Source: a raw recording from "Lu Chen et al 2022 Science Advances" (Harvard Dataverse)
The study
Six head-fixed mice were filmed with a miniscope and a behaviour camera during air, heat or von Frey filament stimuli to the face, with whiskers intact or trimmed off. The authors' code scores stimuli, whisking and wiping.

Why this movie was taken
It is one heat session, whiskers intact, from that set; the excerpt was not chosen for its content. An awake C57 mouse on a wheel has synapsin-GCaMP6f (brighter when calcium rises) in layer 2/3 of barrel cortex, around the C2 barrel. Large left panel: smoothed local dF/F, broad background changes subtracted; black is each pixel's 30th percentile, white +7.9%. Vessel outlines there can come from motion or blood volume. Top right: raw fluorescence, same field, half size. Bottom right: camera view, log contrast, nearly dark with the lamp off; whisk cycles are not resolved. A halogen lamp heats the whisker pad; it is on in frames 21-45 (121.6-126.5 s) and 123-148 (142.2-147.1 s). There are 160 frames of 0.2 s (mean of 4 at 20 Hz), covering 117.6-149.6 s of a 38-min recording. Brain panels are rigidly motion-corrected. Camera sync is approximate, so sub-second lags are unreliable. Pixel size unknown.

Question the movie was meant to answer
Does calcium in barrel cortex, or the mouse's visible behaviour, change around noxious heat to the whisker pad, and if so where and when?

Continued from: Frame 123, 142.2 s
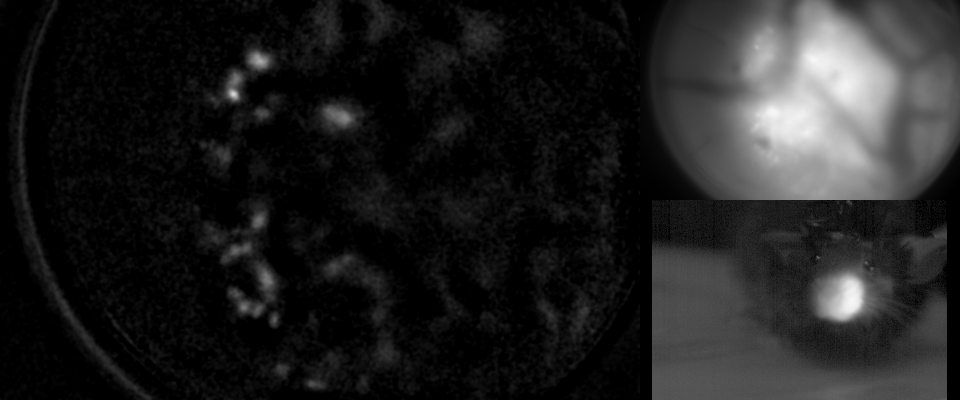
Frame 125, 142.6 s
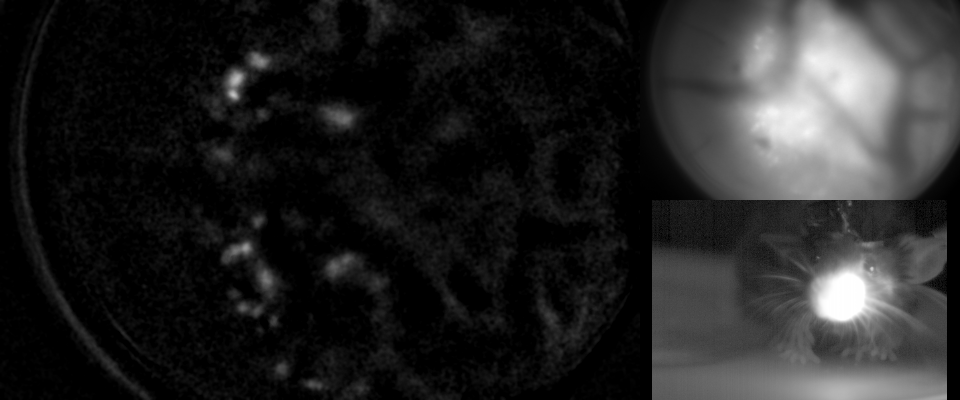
The second heat pulse begins, and the few layer 2/3 sources that brighten in its first 0.4 s start too early to be attributed to warmed skin. Lamp light saturates the snout by 142.6 s, while the skin beneath is probably still warming, so few nociceptors should be firing yet.

One cell of the upper group, at work since 141.5 s, and a spot on the upper edge of the ring, rising from about 142.0 s, both peak at 142.4-142.6 s, and a small spot below the lower cluster flickers up at 142.2-142.4 s. Other active neurons continue or decline: the source toward the middle of the field dims slightly, the uppermost cell fades and the lower part of the ring weakens. A broad patch beside the lower cluster strengthens modestly, but it was present before the lamp and broad vessel-like bands emerge around it by 142.6 s, so blood volume or brain motion could contribute.

The newly lit forepaws are low near the wheel, both with digits spread by 142.6 s, consistent with stepping or a brief stance and not wiping. The whiskers fan widely, but brighter light may simply reveal them.

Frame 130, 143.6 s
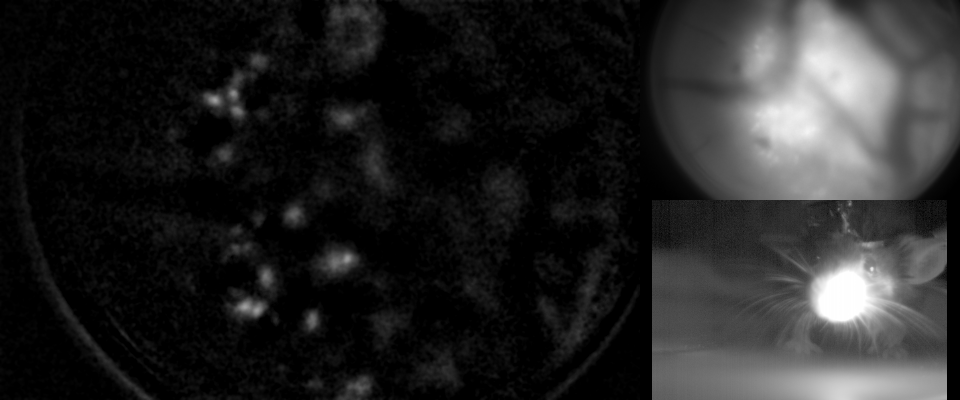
About 0.6 to 1.4 s into the second heating, a new subset of layer 2/3 neurons becomes active while others decline. A compact source between the clusters emerges by 142.8 s and brightens to 143.4 s. It is the same broad spot that rose from about 122.2-122.4 s in the first heating, 0.6-0.8 s after that onset, and it has stayed weaker outside heat so far, which makes it the best candidate for a heat response. Two repeats among dozens of sources, both during running, could still be coincidence. Another source below the lower cluster stands out from 143.0 s, and a spot beside the upper pair rises as that pair dims. These sources keep climbing while the window rim fades and returns, favouring calcium buildup over brain shift. The lower edge of the ring also brightens as its upper edge fades, but the dark patch keeps this less certain.

The turnover as a whole would suit warming skin, but similar turnovers occurred in the dark. The larger ring at the field's far edge and the diffuse patches lie near vessels and probably reflect blood volume or focus.

The forepaws alternately lift and land below the snout, supporting continued stepping without a wipe. Running and whisker movement therefore remain plausible drivers.

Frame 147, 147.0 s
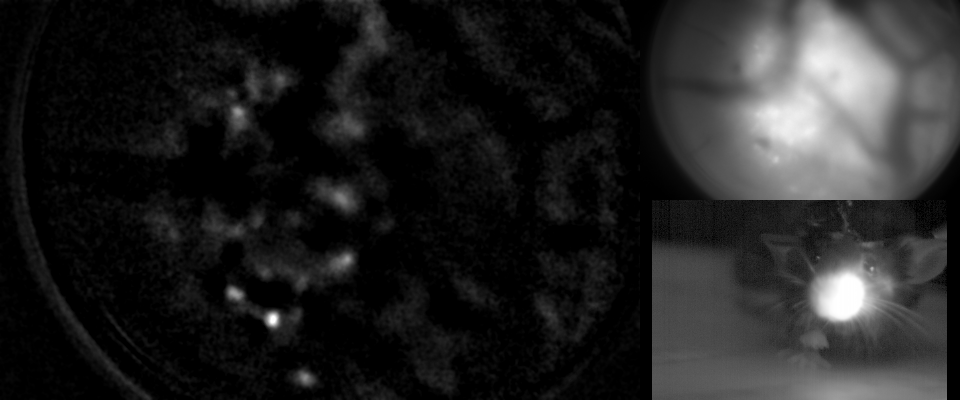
The heated mouse makes a second likely face wipe, and two layer 2/3 sources begin to rise more than a second before it. At 145.4 s the forepaws are low, with a faint paw-like shape already beside the left whiskers. By 145.6 s, about 3.4 s into heating, lit paws overlap the left side of the snout and lie just below it; two paw shapes remain at the snout and cheek at 145.8 s, and the paws are low again by 146.0 s. One paw lifts briefly at 146.6 s without reaching the snout. Delays of about 4.0 and 3.4 s suit a nocifensive response, but paws also rose to the cheek in the dark at 120.0 and 141.1 s, without overlapping the snout, so grooming or high stepping cannot be excluded.

A compact source in the lower cluster and another below it climb from about 144.2 s, peak near 145.6 s and decline by 147.0 s, so contact from the wipe did not start them. Both also brightened at 124.2-124.8 s, about a second before the first likely wipe, yet the first was bright before the first lamp too. Warming skin or preparation to wipe could recruit them, but the first borders the dark patch, and passing wheel marks and paw movements suggest continued running.

By 147.0 s diffuse patches spread as upper spots blur, probably reflecting a focus shift. The lamp is dimming, so fainter whiskers need not mean retraction.

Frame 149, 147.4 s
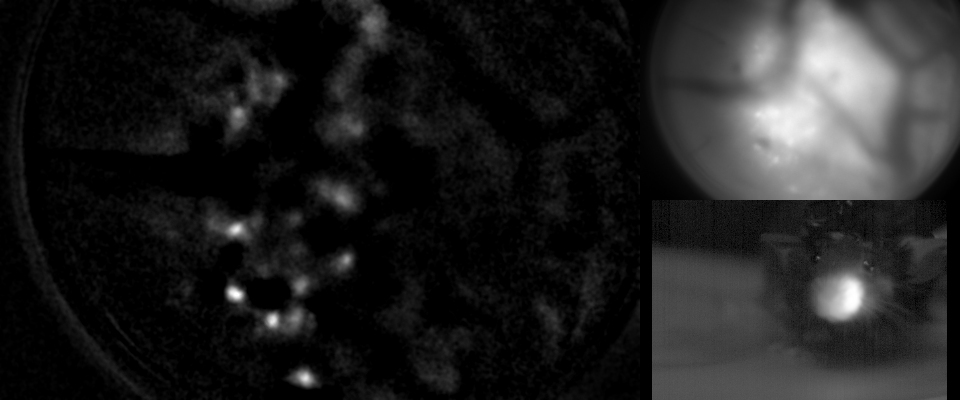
As the second heat pulse ends, fluorescence rises at many layer 2/3 sites together instead of switching off with the lamp. The area of bright signal nearly doubles from 147.0 to 147.4 s. A compact source just above the dark patch's ring brightens at each sample, the source below the cluster climbs, and the one on the left edge of the ring strengthens; that last source also rose just after the first lamp went off, but it had risen at 138.3-139.1 s in the dark as well. Only a few sources fade, among them the cell on the ring's far side, while the upper spots soften slightly. Skin still warm, with nociceptors perhaps still firing, could recruit cells this way, but so could running or a change of brain state.

Focus drift is a serious alternative: the lower cluster looks crisper in the raw image by 147.4 s, while a vessel band darkens, as also happened during earlier joint rises, and the far-side diffuse patches thin out. An offset response therefore cannot be claimed.

The paws appear low on one side of the snout, then the other, supporting continued stepping with no wipe. The snout still glows as the lamp cools.

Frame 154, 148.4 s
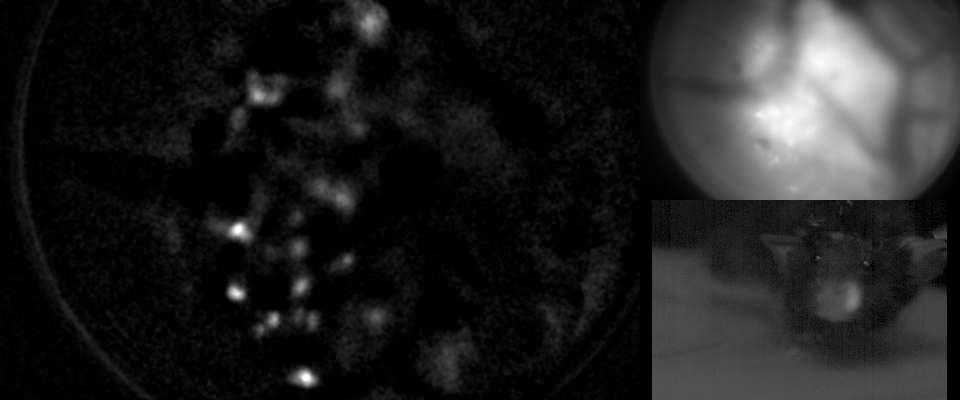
Barrel cortex keeps several layer 2/3 sources active more than a second after the second lamp went off. The compact source just above the dark patch climbs until about 147.8 s and then stays bright, while the lowest source and the one on the patch's left edge remain strong. GCaMP6f decay alone should have dimmed them visibly by now, so continued spiking is likely, although they also stay crisp in the raw image and a favourable focus could help. Cooling skin, running or ongoing activity could sustain that firing.

Around them the set shifts gradually: a spot in the upper string fades and a small one above the dark patch emerges by 148.2 s. The spots below the patch dim and break into smaller points, but a vessel band also fades and far-side diffuse patches return, so blood volume or focus drift may contribute.

The trunk swings out beside the head from 147.8 s, consistent with continued running, and no wipe is visible. The snout's glow still fades, hiding the whiskers.

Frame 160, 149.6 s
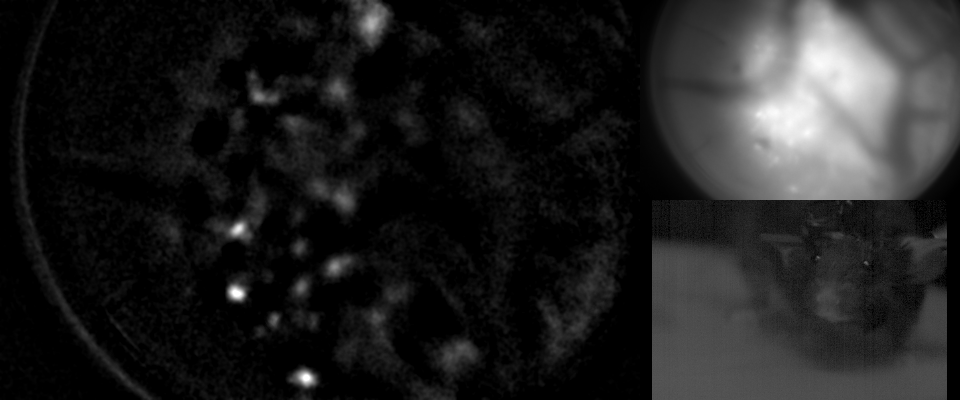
Barrel cortex continues its gradual turnover about 2.5 s after the second lamp pulse, with no return to a common quiet baseline. The layer 2/3 source just above the dark patch finally declines, while the one on the patch's left edge peaks near 148.8 s and remains strong. A broad source at the field's edge beyond the upper cluster, climbing since the lamp dimmed, peaks near 149.2 s, and a weaker oval one on the far side grows and holds. Such opposite trends favour separate spiking in individual cells, although the rim and vessel bands shift from about 149.0 s, so focus may contribute.

The trunk swings and a wheel mark passes, consistent with running. A paw-like shape beside the left whisker pad at 148.8 s and a forepaw below the chin at 149.0 s suggest another brief lift, either a high step or a short stroke, without overlapping the snout.

Across both pulses, the most repeatable event is a likely wipe about 3.4-4.0 s into heating, though lesser paw lifts also occurred without the lamp. One source between the clusters rose early in both heatings. Otherwise cortical sets changed during heat but also in darkness, running or sitting, so two confounded trials show no heat-specific cortical response, without excluding one. In other work, noxious heat on the whisker pad raised layer 2/3 firing in the neighbouring dysgranular zone but not in the barrel field [PMC9243138].

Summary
Facial input reaches barrel cortex through trigeminal, brainstem and thalamic relays. Layer 2/3 neurons there fire sparsely, and GCaMP6f stretches their bursts over about a second. From 117.6 s, individual cells took turns while the mouse sat. It began running at 119.4 s, before the lamp. The first heating (121.6-126.5 s) brought no abrupt response. A small new set rose from about 122.4 s. As the mouse halted at about 124.4 s, many sites brightened together, mixed with a probable focus shift, and peaked as forepaws reached the heated snout (125.7-126.1 s), a likely wipe. The set turned over as running resumed. Activity rose widely as the mouse stopped again (131.1-132.5 s) and subsided by 135.9 s. A small posture shift near 138.1 s preceded another joint rise, and running resumed at 139.3 s. The second heating (142.2-147.1 s) brought gradual turnover, a likely wipe at 145.6-145.8 s and a joint rise as the lamp went off (146.6-147.8 s). Turnover continued to 149.6 s.

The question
The movie answers this partly. Behaviour changed similarly in both trials: paws overlapped the heated side of the snout about 4.0 s (125.7 s) and 3.4 s (145.6 s) into heating. Another mouse in the set made similar strokes 4.2-4.8 s into both its pulses, while one other made none. Paws also rose briefly to cheek height in the dark (120.0, 141.1, 148.8 s) without overlapping the snout, and glare hides contact, so grooming or high steps are possible. Calcium changed during heat in scattered cells of both clusters and between them. One source between the clusters rose about 0.6-0.8 s into both heatings and stayed weaker elsewhere, but across all sources the two responses were no more alike than chance. Neither onset nor offset gave a response separable from running, stopping and focus shifts, and similar changes occurred in darkness. A heat-specific response is neither shown nor excluded. Other work found no noxious-heat increase in barrel-field layer 2/3 firing, but one in the adjacent dysgranular zone [PMC9243138]. Whisking cannot be judged.

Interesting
1. Both halts, one heated (about 124.4 s) and one dark (131.1 s), came with joint layer 2/3 rises. Running usually raises this activity [PMC6565743], so stopping might release a brain-state change, or posture might shift focus. Confidence is moderate that calcium contributed and low on cause, because the 146.6-147.8 s rise came without a halt. Aligning many unheated stops to wheel speed and pupil size, with a calcium-insensitive reference, would test it.

2. Two sources, one in the lower cluster and one below it, brightened about a second before both likely wipes (124.2-124.8 and from 144.2 s), so paw contact did not start them. They might carry warming or preparatory signals, but one was also active before the first lamp without a wipe. Confidence is low. Comparing heated trials with and without wipes, with skin temperature recorded, and silencing barrel cortex would test whether they matter for wiping.

3. Neighbouring cells changed in opposite directions, including an apparent handover at 139.5-140.1 s. Local inhibition or independent inputs could keep their firing separate. Confidence is moderate for separate bursts and low for mechanism. Two-photon imaging with a calcium-insensitive reference, then interneuron silencing, would test this.

